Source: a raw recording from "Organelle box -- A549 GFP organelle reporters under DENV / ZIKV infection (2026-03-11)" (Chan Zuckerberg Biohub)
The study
Live A549 human lung adenocarcinoma cells, each well carrying one GFP-tagged organelle marker, were imaged in 3D on a spinning-disk confocal, uninfected (two wells) or infected with dengue or Zika virus. The collection allows organelle markers and cell appearance to be compared across conditions.

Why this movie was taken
It is one of nine dengue fields with this marker, all from well C5; nobody chose it for what it shows. Left: GFP-tagged EDC4, a P-body marker, as a maximum projection that may not span the cells' whole depth. Right: label-free phase of the same field, one plane. There are only 4 frames, at 0, 6, 12 and 18 h after the first; filming began a few hours after virus was added, dose not given. No channel reports which cells are infected. Scale 0.353 µm per pixel. Fluorescence is reduced in size and shown at fixed contrast with gamma 0.7; the brightest parts can saturate. Bleaching, drift and focus are not corrected. Cells can move, divide or detach unseen between frames. Fields of one well may overlap and are not independent replicates.

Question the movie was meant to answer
Do the distribution or brightness of EDC4-GFP, or the cells' number and shape, change over 18 h in a dengue-infected well, and if so, how?

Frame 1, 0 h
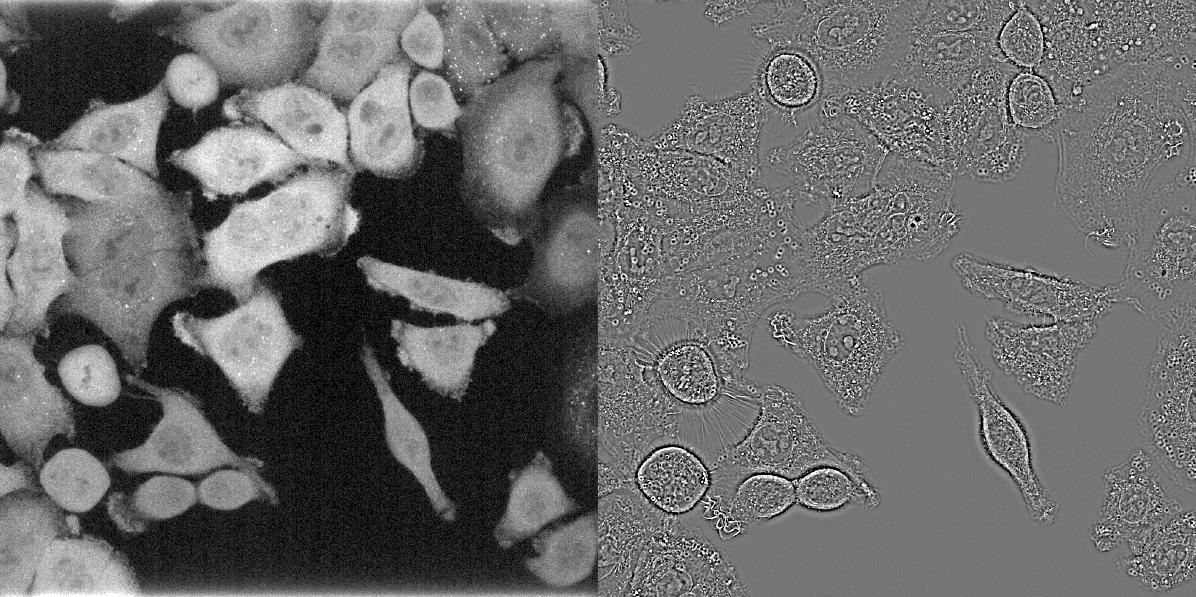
These A549 cells carry GFP on EDC4, a scaffold that brings the decapping enzyme DCP2 and its activator DCP1A together so that mRNAs lose their caps and can be degraded by XRN1. Some EDC4 gathers with untranslated mRNA in P-bodies, condensates without a membrane that exchange material with the cytosol. Dengue replicates its RNA in the cytoplasm on ER membranes, and in other work flaviviruses have reduced P-bodies and stalled XRN1 on viral RNA [PMC3939463]. The experiment asks whether EDC4 is redistributed here.

At this first time point most of the signal is diffuse, with only a few small puncta per cell, probably P-bodies. They are most numerous in dim, flat cells at upper right and are also clear in the cytoplasm of the brighter kite-shaped cell. Nuclei are nearly as bright as cytoplasm apart from dim nucleoli; cytoplasm projected over the nucleus, or autofluorescence, could contribute. Cells differ in brightness, through expression or thickness.

The population looks healthy: most cells are spread, several with ruffled edges, around cell-free gaps, and it is dividing. Of three single round cells anchored by retraction fibres, one carries a dark bar, probably a metaphase plate excluding EDC4-GFP. None of the three shows clear puncta, as expected if P-bodies dissolve in mitosis, which they do in other human cells [PMC3534667]. Two joined, rounded pairs are probably sister cells finishing division. Virus has been present for a few hours, but nothing here shows which cells are infected.

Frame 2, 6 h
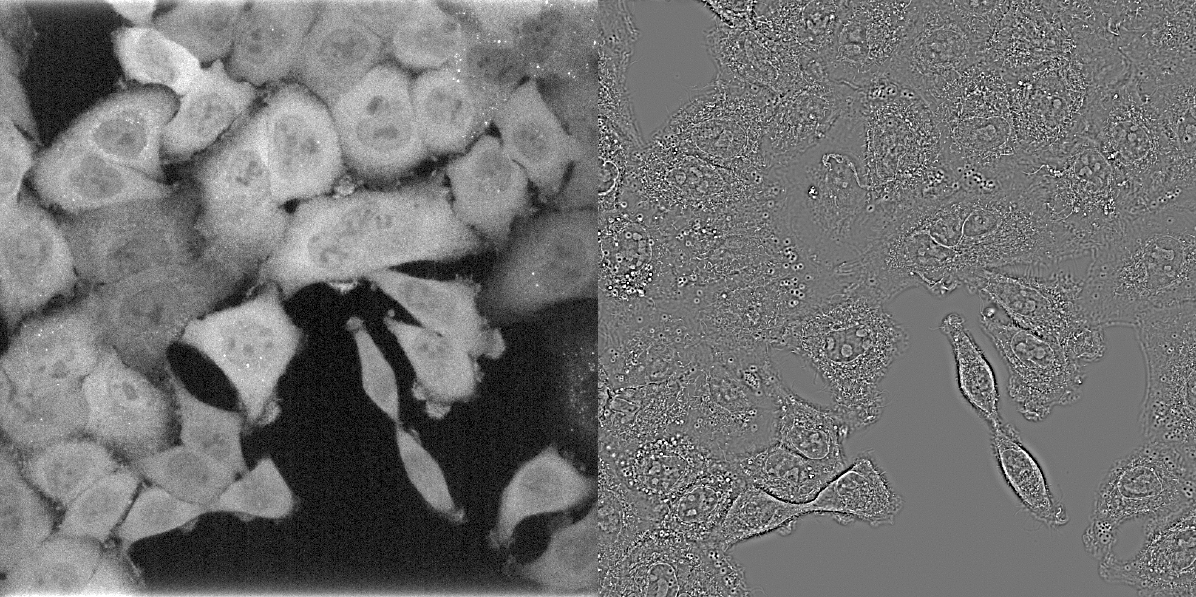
The population is still growing: cells are finishing division and spreading, with no sign of virus-induced damage. None of the rounded cells seen at 0 h remains round. Flat cells now occupy those places, including small neighbours at lower left that are probably new daughters, and the lower joined pair has spread while still meeting at a narrow neck. Where the lone spindle-shaped cell lay, two slender cells now touch end to end, most simply because it divided between frames. Spreading and migration have closed much of the upper gaps.

EDC4 remains mostly diffuse with sparse puncta. The kite-shaped cell keeps several puncta beside its nucleus, so its probable P-bodies have neither dispersed nor obviously multiplied. Nuclei and nucleoli stand out more darkly in many cells, perhaps because flattening leaves less cytoplasm over the nucleus, though focus could contribute. Any dengue effect on P-bodies is either absent so far, too subtle to see here, or confined to cells we cannot identify.

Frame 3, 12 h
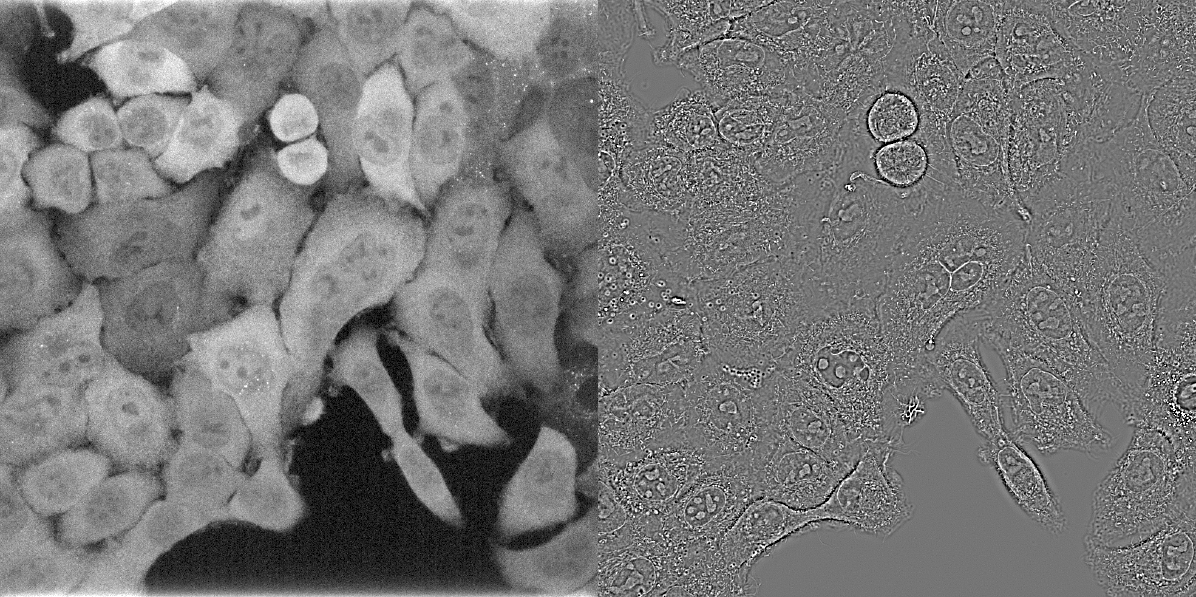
The population keeps dividing and closing its gaps, so dengue exposure has not visibly arrested the cell cycle or caused widespread cell loss. In the upper middle, two rounded sisters pressed together are completing a division. Their EDC4-GFP looks brighter, probably because rounding thickens them, and darker bands in each, facing one another, are probably condensed chromatin excluding the protein. Neither sister shows clear puncta, in keeping with P-bodies dissolving in mitosis. At upper left, four compact cells lie where two larger ones were, most simply two divisions between frames. The large multilobed or multinucleate cell has turned and extended toward the kite-shaped cell, while the upper slender cell broadens but stays joined to its partner.

Puncta are thinning across the field: about 40 stand out where about 75 did at 6 h, although cells cover more ground. Smaller P-bodies in newly divided cells, bleaching or a focus change could each contribute. Uninfected fields also carry fewer puncta per area by this time, so this is not evidence of dengue acting on P-bodies. The kite-shaped cell still holds several, now beside or over its nucleus. They stand out because the nucleus has become darker around them, and their number is within the range seen at 0 and 6 h. Dim cells at upper right also keep puncta, so P-bodies have not been lost altogether, but infection of any of these cells is unknown.

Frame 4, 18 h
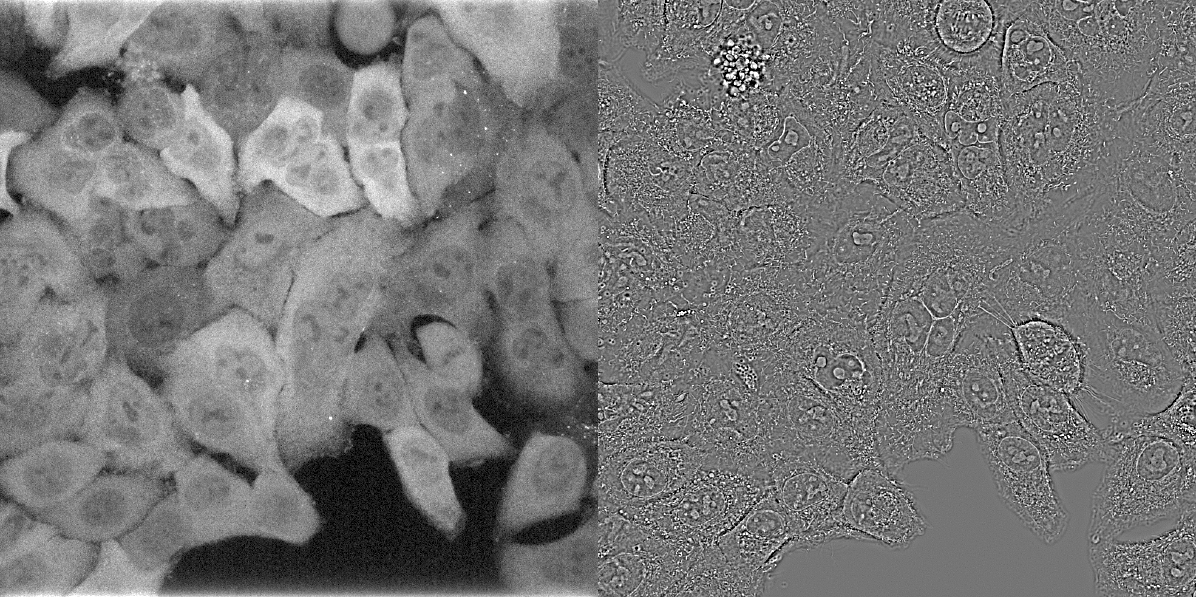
The population is still dividing and filling its gaps, but one cell is now dying. At upper left a cell has broken into a cluster of blebs with faint, granular EDC4-GFP, as in apoptosis. It lies where a bright, flat cell was at 12 h, so that cell probably died and lost most of its EDC4-GFP within six hours. Dengue could have killed it, but uninfected cultures lose occasional cells too.

The sisters that were round at 12 h have probably become the bright, flattened pair near the same place. Two small cells replace their bright neighbour, most simply after a division. Another cell, right of centre, has rounded on retraction fibres, and the dark bar across it is probably a metaphase plate excluding EDC4-GFP. A second, fully round cell has appeared at the upper edge; two parallel bands inside it in the phase image may be separating chromosomes. The slender pair's neck is gone, and the lower cell has shortened and broadened.

The kite-shaped cell is down to one or two bright puncta from the several it held before. Its P-bodies may have shrunk or dissolved as less untranslated mRNA was stored, or moved out of the imaged depth. Its border with the cell below is no longer clear, through overlap or possibly fusion. Puncta persist in the dim upper-right area, though fewer than at 12 h. Elsewhere EDC4 stays mostly diffuse with sparse puncta, in numbers similar to 12 h, although effects in unidentified infected cells remain possible.

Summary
EDC4 is a decapping scaffold found both diffusely and in P-bodies, where untranslated mRNAs gather with decay proteins. These A549 cells held most EDC4-GFP in the diffuse pool throughout, with sparse puncta, probably P-bodies, concentrated in a few cells, above all dim ones at upper right.

The population kept growing. At 0 h several cells were rounded, one with a probable metaphase plate, some in joined pairs. By 6 h flat cells occupied their places, including probable new daughters, and spreading had closed much of the upper gaps. At 12 h two rounded sisters were completing division, and four compact cells lay where two larger ones had been. At 18 h two more cells were rounded, one with a probable metaphase plate, while one cell had fragmented as in apoptosis.

Puncta became sparser. About 75 stood out at 0 and 6 h and 40 to 50 at 12 and 18 h, while the cells spread over more ground. The kite-shaped cell held several until 12 h and only one or two at 18 h. Changing mRNA storage could do this, but so could focus or bleaching. Dengue's contribution is unknown because infected cells are unmarked.

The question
Partly answered. EDC4-GFP stays mainly diffuse, and its puncta thin out: from about 7.5 to 2 per 1000 µm² of cell area. Three uninfected fields show a similar fall (from 5–7 to 1–3), so the thinning is not specific to dengue; crowding, flattening, bleaching or focus could all play a part. The diffuse signal dims by about 15% here and 12–14% in the uninfected fields, so lower EDC4 abundance cannot be inferred. Cells became more numerous and more closely packed: cell-free ground fell from about 36% to 9%, and it also shrank in every uninfected field checked. Mitotic rounding continued, and one cell had died by 18 h; no such blebbed cell was evident in those uninfected fields, but one death is too few to blame on the virus. Without an infection marker, a late effect, or one in few cells, could be missed.

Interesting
1. Puncta do not follow overall EDC4-GFP level: the dim upper-right cells contain many while many brighter cells have almost none, and a large dim uninfected cell is also rich in them. P-body assembly may depend more on untranslated mRNA, partner proteins or cell-cycle stage than on EDC4 concentration; in other human cells P-bodies increase in S/G2 and vanish in mitosis [PMC3534667]. Moderately sure of the pattern, not of the cause. Stain DCP1A or DDX6 together with dengue RNA or NS3, and measure total EDC4 per cell.

2. Two pairs stay joined for hours: the slender pair by a neck at 6 and 12 h, gone by 18 h, and the lower pair from 0 h, when rounded, through 12 h. If they are sisters, abscission may be slow; adhesion between neighbours is the alternative. Low confidence. Image every few minutes with midbody and membrane markers, infected and uninfected.

3. The large multilobed or multinucleate cell is already abnormal at 0 h and persists to 18 h, its nuclei or lobes meeting along sharp lines at the later times. An uninfected cell likewise keeps two nuclei pressed along a sharp line for 18 h, so this needs no dengue. Failed cytokinesis or cell fusion could explain it. Fairly sure of the abnormal nucleus, unsure of its origin. Track nuclei and membranes, stain lamin and measure DNA content.

